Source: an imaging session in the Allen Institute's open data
# A lick-related ensemble in motor cortex drops out of a task while nearby noradrenaline axons keep bursting

A thirsty mouse could pull a water spout toward its mouth by activating one neuron in its motor cortex. Twice the experimenter made that harder, and both times the neuron eventually fell almost silent. About forty cells that acted with it went quiet too, a different set became more active, and slow waves grew across the tissue.

The same patch of cortex held labelled axons from the locus coeruleus, the brainstem source of noradrenaline and an obvious suspect when an animal stops working. These axons brightened as most bouts of cortical activity began, and their signal fell when water arrived. Yet they kept bursting through the long runs of failure, at about three quarters of their usual rate. Between the two collapses, the neuron acquired a strong, well-timed burst of its own, kept it for three minutes and lost it. All of this comes from one 35-minute session in one mouse.

## The circuit and the task

Layer 2/3 of motor cortex combines sensory and thalamic input, recirculates it locally and drives the deeper cells that command movement. Noradrenergic axons wander through it. From other work, their activity follows pupil dilation and movement, and is partly shared across distant cortical areas (Reimer and colleagues, 2016; Collins and colleagues, 2023).

Here a red calcium indicator reported 234 neurons, probably mostly excitatory, in a field half a millimetre wide and about 200 µm below the surface of primary motor cortex. A green indicator, targeted to noradrenergic cells, reported the axons. The mouse was an adult female, head-fixed in a tube. Her previous training is not documented. Neuronal activity is given as percent brightening above rest.

Each trial began with a tone. Whenever one chosen cell, the conditioned neuron, glowed above a threshold, the spout stepped closer, and faster for a brighter signal. Nine steps within ten seconds brought it into position, and a lick then released water. In published work on this task, mice typically raise the chosen cell's activity within tens of trials, more than that of its neighbours (Daie and colleagues, 2026, a preprint).

## 1. A harder task did not draw more from the neuron

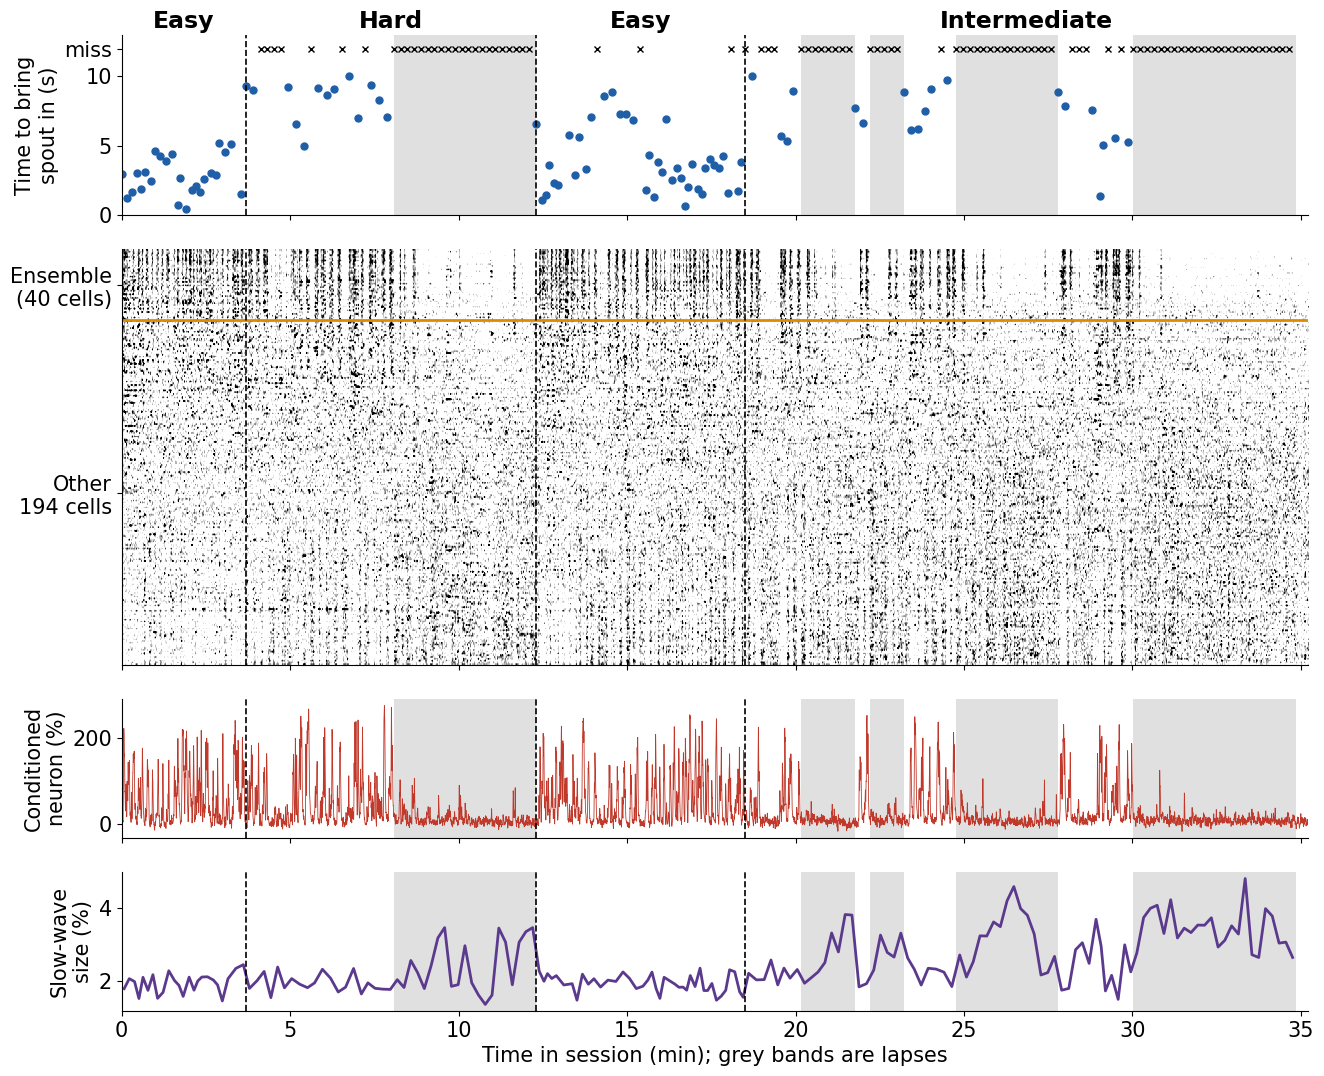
The figure shows the whole session, in four blocks with different settings of the link between neuron and spout. At the easy setting, all 24 trials succeeded, in a median of 2.8 seconds. Then the spout's sensitivity was cut to a nominal fifth, which in practice gave about 30% as many steps for the same signal. Successes now took 9.0 seconds, and 13 of the next 20 trials were rewarded. The neuron's average activity while it controlled the spout barely changed, from 22% to 25%. It earned water by accumulating similar activity for longer. Then came 21 misses in a row.

When the easy setting returned, success returned at once, on 38 of 41 trials. Satiety or a damaged cell therefore cannot explain the first collapse. A final, intermediate setting, nominally 40% of the easy sensitivity and in practice 55%, yielded only 19 successes in 81 trials.

Five runs of at least five misses, called lapses here, filled nearly 15 minutes. The remaining time is called working. The late lapses have several possible causes. Thirst was presumably waning, and the cells lost about 22% of their resting brightness over the session while the threshold stayed fixed. The neuron's resting signal was above threshold 53% of the time at the start and only 13% at the end, so the task also grew harder unannounced.

## 2. The conditioned neuron belonged to a ready-made ensemble active around licking

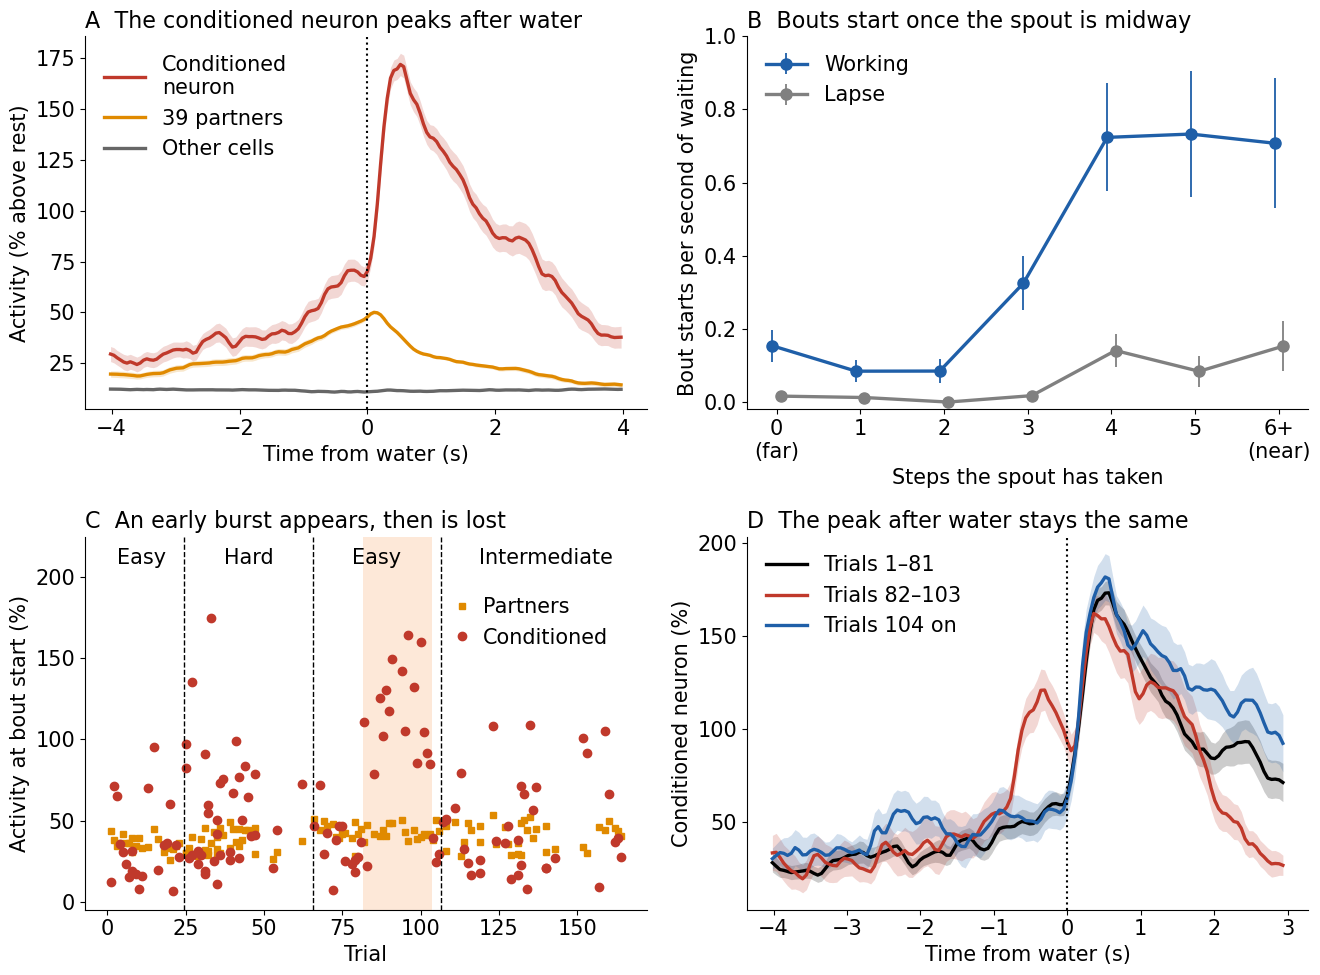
The conditioned neuron and 39 partners, 17% of the population, rose and fell together. Their average pairwise correlation was 0.30, against 0.01 among the other cells. The group had soft edges but was reproducible: the forty cells chosen from the first half of the session still correlated at 0.24 in the second. Its members were scattered, 240 µm apart on average against 248 µm for any two cells. Brain motion and the glow of surrounding fibres explained little of their coupling.

This ensemble was active in 178 bouts, typically lasting 3.3 seconds. On successful trials a bout began a median of 1.8 seconds before water and ended 2.3 seconds after. Bouts filled 30% of the session and contained 93% of all licks. A third of bouts involved no contact with the spout, although the mouse may have been licking the air. Of the 39 partners, 29 were more active just before water than during steady drinking, so much of the group may serve anticipation or reaching for the spout.

The conditioned neuron did most of its work too late to count (panel A). It averaged 58% in the second before water and 138% in the second after, peaking about half a second into drinking. On successful trials, only a quarter of its activity fell in the period when it could move the spout. Early, dry touches of the tongue came with 52% activity, against 140% for touches that released water. The cell seems tied to drinking itself, though taste, swallowing and vigorous licking cannot be separated here.

The grouping existed before that day's conditioning. During a three-minute recording beforehand, 33 of the cells were also followed, about half of them ensemble members. Their pattern of pairwise correlations matched the task's at 0.81, where shuffled cell identities rarely exceeded 0.25. That recording was not pure rest. The ensemble was mostly quiet for the first 90 seconds, when the match was only 0.26, and it became active just after the first of four test trials. The likely explanation is that the interface tapped an existing circuit for mouth movements, perhaps shaped by earlier training and held together by shared input or mutual excitation.

## 3. Licking was written across much of the population

In the second before water, 25% of the neurons were more active than between trials and 16% were less active. During early drinking the shares were 24% and 23%. Only 6% responded to the tone. The suppressed share is the least certain, because it depends on how much surrounding glow is attributed to each cell.

Modest numbers of cells could tell half-seconds with licking from those without, on trials not used to fit the readout. On a scale where 0.5 is chance and 1 is perfect, one random cell scored 0.56, ten scored 0.80, forty scored 0.90 and all together scored 0.94. Brain motion alone scored 0.70. The conditioned neuron by itself reached 0.87, as good as about twenty random cells. Most licks followed water, so these scores also reflect reward.

The 194 cells outside the ensemble scored 0.92, although their average activity stayed flat around water. Their rises and falls cancelled. Local inhibition recruited by the active cells could produce such a balance, but it was not measured.

## 4. The ensemble waited for the spout

The tone did little to start the ensemble. Sixteen bouts began in the second after it, where chance predicts 18. The spout's position mattered far more (panel B). In working periods, a quiet ensemble started a bout at a rate of about 0.1 per second until the spout had taken three steps. The rate then jumped to 0.3, and levelled off at about 0.7 from the fourth step on. Position still mattered after allowing for elapsed time, task setting and the cells' own recent activity. Even the spout's position a second earlier predicted bouts, so the link is not just a waking neuron pulling the spout.

The spout could advance without a bout because the neuron's resting flicker, a mix of measurement noise and weak activity, often crossed the threshold. On successful trials, 36% of steps were taken while the ensemble was quiet.

The recovery from the first lapse shows the sequence. After more than four minutes without water, the easy setting returned and the spout took six steps with the ensemble still quiet. A bout began at 4.8 seconds, and water followed at 6.6 seconds.

This suggests a feedback loop that runs through the outside world. Flicker brings the spout partway. The mouse senses it and prepares to lick, which recruits the ensemble, and the conditioned neuron pulls the spout the rest of the way. Lowering the sensitivity would delay that loop's trigger. This reading is an inference, since the spout's position was not varied independently of the neuron. It is also incomplete: the spout still took at least three steps on 61 of the 73 lapse trials, yet bouts started at about a fifth of the usual rate or less.

## 5. The neuron found a useful burst, then lost it

On trial 82, after a string of slow successes, the conditioned neuron changed abruptly (panels C and D). In the first second of a bout, before any water, its activity had averaged 40%. Through trial 103 it averaged 118%. Afterwards it fell back to 45%. Its partners changed far less on average, from 34% to 40% to 39%. The median time to bring in the spout shortened from 5.7 seconds earlier in that easy block to 3.4 seconds. That was still no faster than the opening block, when the brighter resting signal did more of the work.

No other neuron gained as much, though two gained more than half as much, and only a handful gained reliably. The episode was noticed after the fact and rests on fewer than twenty bouts, but none of 2,000 reshufflings of the bouts produced so strong a run anywhere in the session. A shift in focus is unlikely, because the same cell's response to water was 134%, 134% and 136% across the three periods.

The burst resembles the sparse learning reported for this task. It weakened over its last few trials, however, and was gone by trial 104, while it was still earning water at the easy setting. The intermediate setting arrived three trials later, so it did not cause the loss, and it did not bring the burst back. Such a quick onset and loss suggest that the mouse adopted and then dropped a strategy, perhaps a particular movement, more than they suggest a lasting change in synapses. That remains a guess.

## 6. Noradrenergic axons marked the start of action and fell with reward

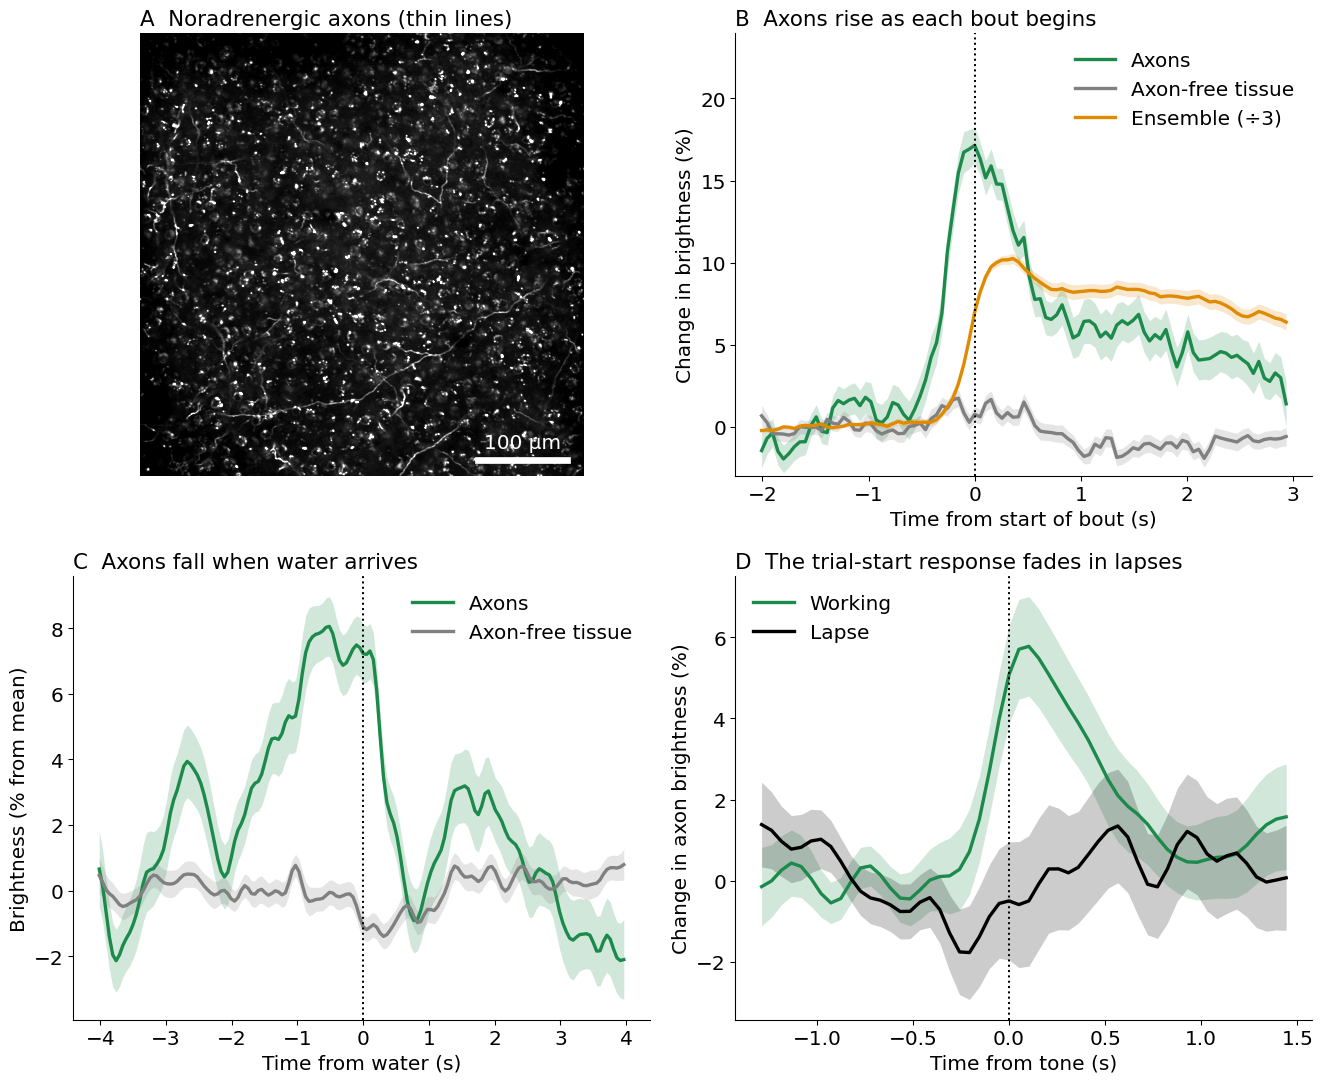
Long, thin axons crossed the field among bright specks of natural tissue fluorescence (panel A). Their signal is pooled from small patches that lay on them, so it describes the fibres as a group and understates their true brightening. Axons on opposite sides of the field rose and fell together, with a correlation of 0.73. Some may be branches of the same cell.

When the ensemble began a bout after at least two quiet seconds, the axons brightened by 14% on average, and they rose in 91% of 119 such cases (panel B). Equally bright tissue without axons changed by 1%. A rise of about 8% remained after allowing for motion and for the red signal from neighbouring cells. The burst was as large for bouts that never touched the spout (16%) as for those that did (14%).

The axons reached half their peak 0.23 seconds before the ensemble did. This does not show that noradrenaline starts the bout. The two indicators differ in speed, and a small jolt of the brain, a sign of body movement, began as early as the axon signal. A shared command to act could drive all three.

Water brought no further burst (panel C). The axon signal fell by 7 percentage points within about a second, dropping on 81% of rewards, just as the conditioned neuron reached its peak. Some of this is the opening burst fading, but a fall of 5 points remained when the bout was already more than two seconds old. Even the seven rewards that ended three or more misses brought no clear rise.

A 2026 study in Nature found reward prediction error signals in locus coeruleus neurons projecting to cortex during a choice task. The present result need not conflict with that, because the approaching spout announced the water well in advance. Here the axons appear to accompany the mobilising of an action and to relax once it pays off.

## 7. In lapses the cortex changed state

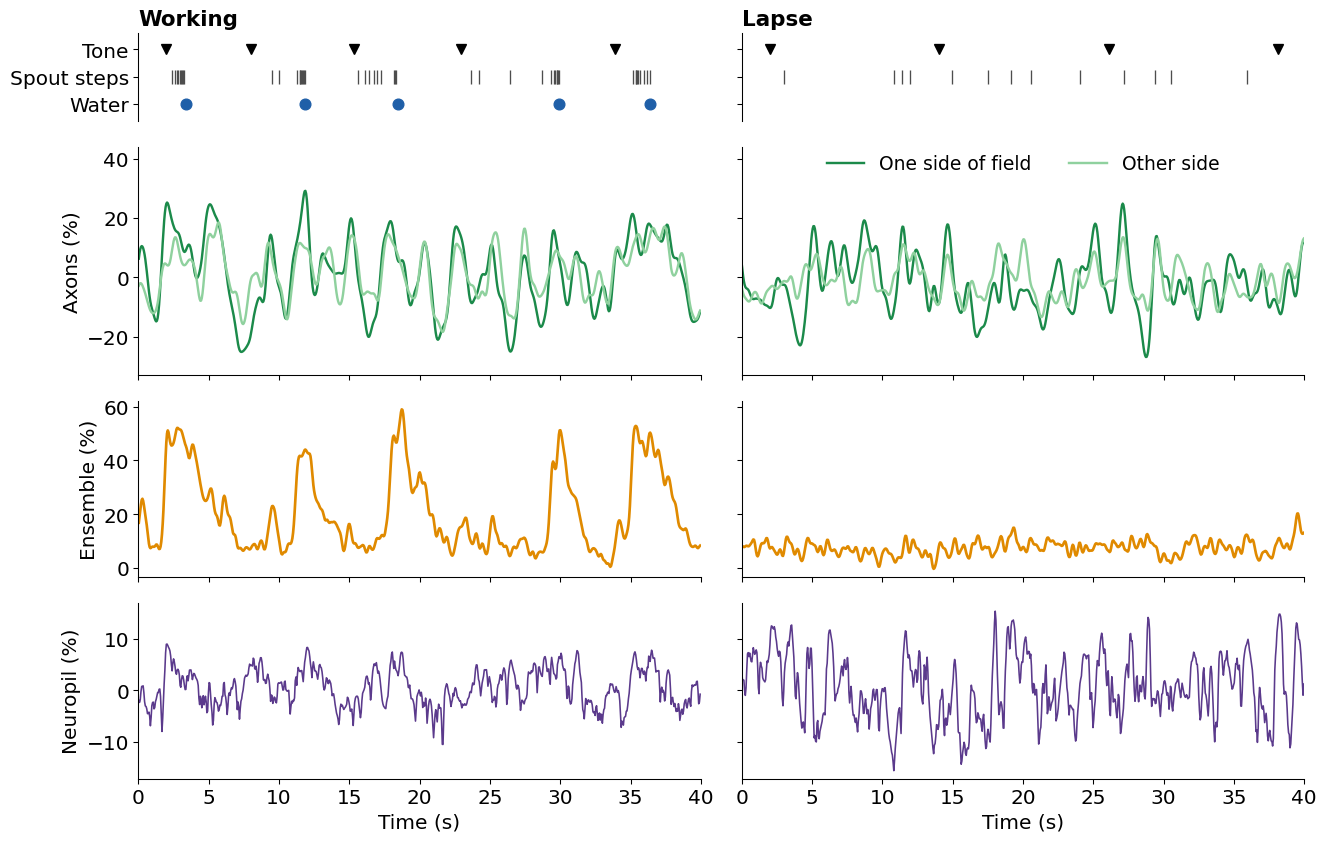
The figure compares forty seconds of working with forty seconds of a lapse. The ensemble was in a bout for 46% of working time and 6% of lapse time. That is partly true by definition, since misses require a quiet conditioned neuron. The behaviour of the remaining tissue is more telling.

The cortex did not simply go quiet. While 58 neurons were reliably less active in lapses, including 35 ensemble members, 52 were reliably more active. Average activity outside the ensemble was unchanged, at 11% in both conditions. Even in the pauses between bouts, the population's pattern distinguished lapse trials from working trials with a score of 0.93, where chance rarely exceeded 0.68.

The neuropil, the mesh of fibres between cell bodies, developed larger waves that were shared across the field. Its fluctuations at 0.5 to 3 cycles per second grew from 2.1% to 3.1% of its brightness. The difference held when only pauses between bouts were compared. Brain motion did not increase, and the inert fluorescent specks showed no such change. The waves grew in all five lapses and shrank whenever work resumed, so steady drift cannot account for them.

Slow, shared fluctuations are a familiar sign of low arousal, and the mouse may have become drowsy. But the waves built up as failure went on, from 2.5% in the first two trials of a lapse to 3.2% later, and part of the first lapse passed without them. Nor could activity just before the tone reliably predict whether a miss would be followed by a success. The change of state may therefore follow giving up and help to prolong it.

## 8. The axons kept bursting when the ensemble no longer followed

If lapses reflected a shutdown of the locus coeruleus, its axons should have gone quiet. Instead their signal rose and fell continually in both states, and the two sides of the field stayed in step. Counting crests more than 10% above the running average as bursts, there were 11.7 per minute during work and 8.8 during lapses, of similar size. Axon-free tissue produced only one or two such peaks a minute. Over the same comparison, ensemble bouts fell from 7.4 to 1.7 per minute. The axons' mean signal was only 2.5% lower in lapses, and that difference disappeared when bouts were left out.

During work, 61% of axon bursts that found the ensemble quiet were accompanied by a bout. In lapses only 15% were. Both figures exceed chance, 31% and 4% respectively, so the association survived even though bouts had become rare. Bursts in lapses were also followed by a brief 17% shrinkage of the slow waves, as expected of a momentary arousal.

One axon response did fade. At the start of a working trial the axons brightened by 4.6%, and in lapses they showed no clear response (panel D of the axon figure). This response began just before the tone, as the spout was drawn back. The spout travels farther back after a success, and nearly every lapse trial followed a miss, so a weaker stimulus could explain the whole loss.

## What the session suggests

In this mouse, control of a single neuron rested mostly on an existing ensemble that switched on as water came near and stayed on through licking. Noradrenergic axons brightened at nine in ten such starts, but a burst did not ensure one. A reasonable guess is that the locus coeruleus supplies brief, general arousal, while another input, perhaps from frontal cortex or through the basal ganglia and thalamus, determines whether the action is worth starting. Axonal calcium is not a measure of transmitter release, and neither pupil size nor body movement was measured directly. Moving the spout or stimulating the axons during a lapse would test which of them can restart the circuit.

